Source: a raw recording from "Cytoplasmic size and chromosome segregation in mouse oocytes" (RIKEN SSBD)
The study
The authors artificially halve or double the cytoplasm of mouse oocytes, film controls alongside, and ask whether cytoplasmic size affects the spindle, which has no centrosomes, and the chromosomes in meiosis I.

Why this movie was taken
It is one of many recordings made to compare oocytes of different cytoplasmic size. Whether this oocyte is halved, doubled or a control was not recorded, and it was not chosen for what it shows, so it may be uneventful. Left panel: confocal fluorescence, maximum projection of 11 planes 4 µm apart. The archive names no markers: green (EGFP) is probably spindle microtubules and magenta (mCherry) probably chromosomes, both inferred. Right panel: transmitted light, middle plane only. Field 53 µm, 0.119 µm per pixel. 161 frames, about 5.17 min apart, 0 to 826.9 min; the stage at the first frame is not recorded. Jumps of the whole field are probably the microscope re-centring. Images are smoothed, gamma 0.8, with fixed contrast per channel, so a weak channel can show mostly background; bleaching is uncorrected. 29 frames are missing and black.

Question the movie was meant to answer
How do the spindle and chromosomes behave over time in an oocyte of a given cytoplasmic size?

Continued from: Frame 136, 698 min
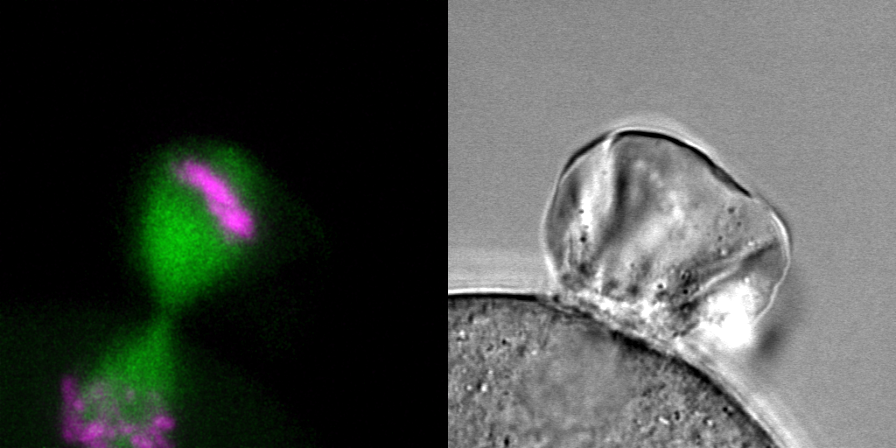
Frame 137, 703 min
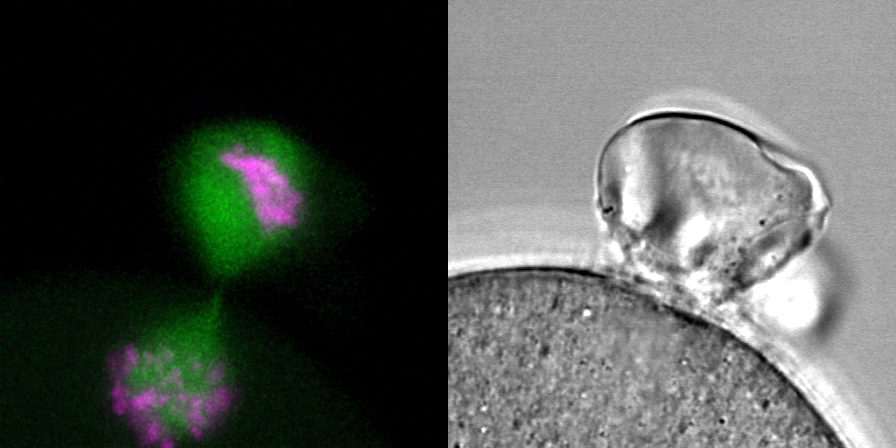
The oocyte and polar body are now joined by no more than a fine microtubule thread, so cytokinesis is nearing completion. The neck narrows from about 2 to 1 µm and nearly fades where the thread meets the polar body's microtubules. This is probably a midbody with its dense overlap zone excluding the marker, though the last microtubules there may be disappearing; severing of the membrane can't be judged.

The polar body's chromosomes also begin to loosen, roughly 10–20 min after the oocyte's. Their bar thickens from about 3 to 5 µm and develops gaps while microtubules surround it. The earlier contrast between the sets was therefore at least partly a delay, although tilting could broaden the plate too.

The oocyte's set, back in view, spans about 15 µm as scattered bodies with microtubules among them. This supports real dispersal and is probably an early step toward a meiosis II spindle; no new poles are visible.

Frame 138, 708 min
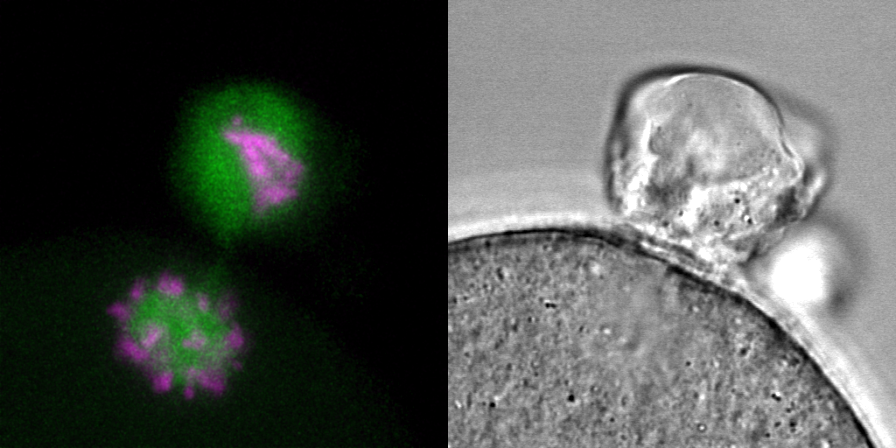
The oocyte is rebuilding its microtubules into a rounded mass around the chromosomes it kept, which strongly supports the start of meiosis II spindle assembly. The horseshoe, open toward the neck at 703 min, has closed into a ring 14–16 µm across, with distinct bodies now on the neck-facing side and a few across the middle. These are probably homologues' sister-chromatid pairs, still condensed with no nucleus between divisions. The layout recalls the apolar ball of meiosis I, and chromosome-driven microtubule growth probably pushes them outward again; rotation toward a face-on view could also close the ring. No poles are evident.

The fan leading to the neck has collapsed and the fine thread has faded to faint haze, so the spindle link is nearly dismantled, though membrane severing remains unproven.

In the polar body, microtubules lose their taper toward the neck and become a diffuse, rounded mass. Its chromosomes loosen slightly into a ragged wedge about 2 µm deeper from the outer cortex, but they form no ring.

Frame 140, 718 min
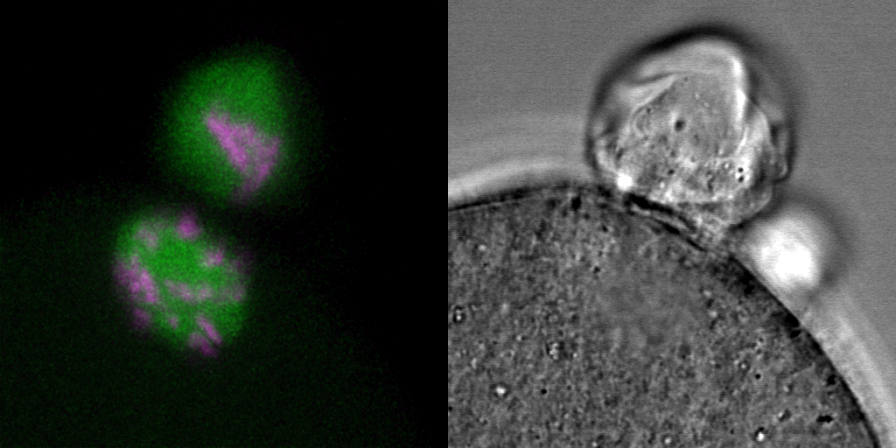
The oocyte is stretching its second-meiosis microtubule mass, possibly the first step toward bipolarity, within about 10 min of its chromosomes forming a ring. The rounded mass becomes an oval about 19 by 13 µm at 713 min and keeps that shape at 718 min, its long axis roughly along the cortex. Both ends stay broad, with no focused poles, and after the transient stretch at 357 min, tilting could again explain this one. The mass is not clearly denser, but its total microtubule signal rises by about a fifth from 708 min and reaches out among chromosomes that had surrounded it, so polymer is probably still being added.

The chromosome ring breaks up: bodies now lie across the middle and crowd along one side, with no metaphase plate yet. The near edge lies almost against the cortex beneath the polar body, so this spindle is assembling where the first one left its chromosomes.

The haze linking the cells is gone, so the microtubule bridge is probably fully dismantled; membrane severing still can't be confirmed. The polar body's chromosomes remain a ragged wedge in diffuse microtubules, without comparable reorganisation. The polar body itself has narrowed in view from about 27 to 23 µm since 708 min, and a rounded body about 10 µm wide sits separately at its base, perhaps a shed fragment; rotation could also explain the narrowing.

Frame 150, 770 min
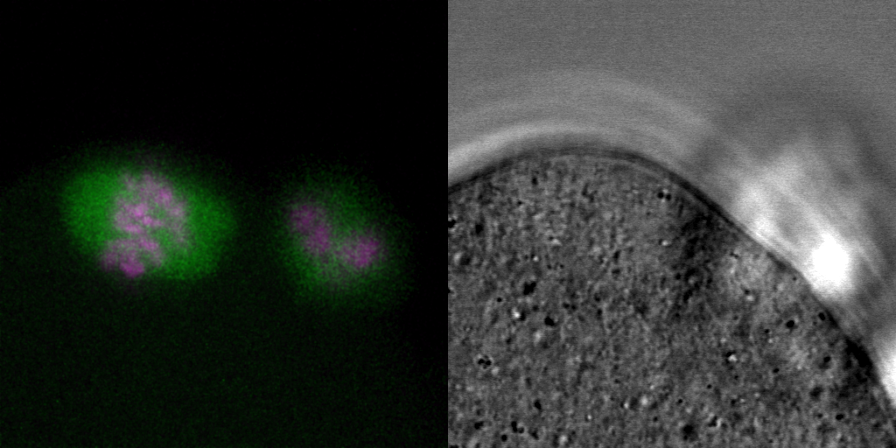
The oocyte has organised its second-meiosis microtubules into a bipolar spindle and is aligning its chromosomes, though no tight plate has formed. At 729–744 min roughly 20 small bodies, matching the expected sister-chromatid pairs, lie scattered through a mass without clear poles, so the oval at 713–718 min was not yet bipolarity. One body just outside it at 729–734 min is no longer apart by 744 min, probably captured by microtubules. By 755 min microtubules extend beyond the chromosomes on two sides; by 770 min they form a broad-ended spindle about 20 µm long around an uneven chromosome band. This takes under an hour from the ring stage, against hours in meiosis I, probably because CDK1, motors and organising centres are already active.

The spindle lies near the cortex, roughly parallel to it, as usual in mouse meiosis II. The polar body shifts along the surface and out of focus, suggesting cell rotation; its chromosomes split into two clumps without an organised spindle.

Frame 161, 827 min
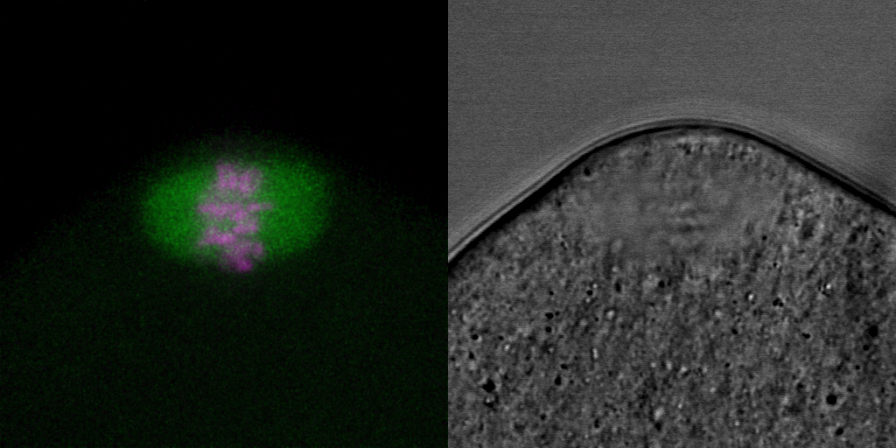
The oocyte is tightening chromosome alignment on its meiosis II spindle, and the movie ends with a metaphase-like band and no sign of anaphase II. The band seen at 770 min was not stable: by 791–796 min the chromosomes spread over about 12–13 µm along the spindle, then gather to about 9 µm by 827 min, most of them within 6 µm. Kinetochores may be trading and correcting attachments, though a tilting spindle would also broaden the band. The spindle lengthens slightly, to about 22 µm, with broad ends probably organised by acentrosomal microtubule-organising centres. It excludes organelles and stays parallel to the cortex, within a few micrometres.

The cortex over it is more sharply domed than at its flanks, perhaps through the actin cap that chromosomes induce in other mouse oocytes. The polar body leaves view by 780 min, probably through rotation, so its fate is unknown. Mouse oocytes normally arrest at metaphase II until fertilisation; this recording ends too soon to demonstrate that.

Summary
This mouse oocyte assembles spindles without centrosomes, probably through chromosome-driven microtubule growth followed by motor sorting. Its fluctuating nucleus condensed its chromatin and broke down at about 119–129 min. Probable microtubules appeared among the chromosomes by 145 min, forming an apolar mass about 20 µm wide with bivalents (351 min frame). The mass stayed without clear poles for hours, then elongated to a bipolar spindle about 25 µm long by 455–470 min. The spindle approached the cortex, suggesting migration that is actin-driven in other mouse oocytes. Homologues began separating at 594–600 min; the sets were 14 µm apart at 605 min, with the spindle driven into a cortical bulge, and about 29 µm apart by 631 min. The furrow narrowed quickly to about 7 µm (631 min), slowly to about 4 µm (672 min), then to a fine thread (703 min), and the microtubule link disappeared by 713–718 min. The oocyte kept its chromosomes condensed and formed a second bipolar spindle by 770 min, still in metaphase-like alignment at 827 min. The polar body built no organised spindle while visible.

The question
Partly. For this one oocyte, the sequence is clear: a long apolar stage (351 min), late bipolarity (455–470 min), alignment that looks alternately tight and loose (481–574 min), then separation into two sets about 8 h after nuclear breakdown (600–636 min). One dim body lay between the sets at 605 min and was gone by 615 min, so a brief laggard is possible but no lasting one is seen. Chromosome counts in each set, hence aneuploidy, can't be determined. The effect of cytoplasmic size isn't testable here. The whole cell never appears, and its exposed arcs are too short and off-plane to give a diameter. In early frames, though, cytoplasm fills the whole field, so the cell is at least about 70–75 µm across. Normal mouse oocytes are 70–80 µm (PMC4728387), so that argues against a halved oocyte but leaves control or doubled open. Size-matched recordings are needed.

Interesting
1. The oocyte's chromosome set loosened at 682–693 min; the polar body's followed at about 703 min and never formed a spindle. The two cells may differ in CDK1 activity or organising material. The contrast is fairly clear, its cause speculative. Test: CDK1 or cyclin B reporters in both cells, with organising centres labelled.

2. The bivalent band was tight at 481–496 and 527–537 min and broad in between and before anaphase. The spindle tended to look shorter when the band looked broad, so tilt probably explains much of this; real misalignment may add to it, and the dim body at 605 min could be a late-separating pair. I am unsure. Test: 3D kinetochore tracking with a MAD2 reporter, across oocyte sizes.

3. The polar body repeatedly creased, lobed and smoothed (631–667 min) while staying about 28 µm wide. Its cortex may contract unevenly, perhaps releasing pressure during cytokinesis. I am moderately sure of the reshaping, though rotation contributes, and unsure of the cause. Test: myosin and actin reporters in fast 3D imaging, with acute myosin inhibition.

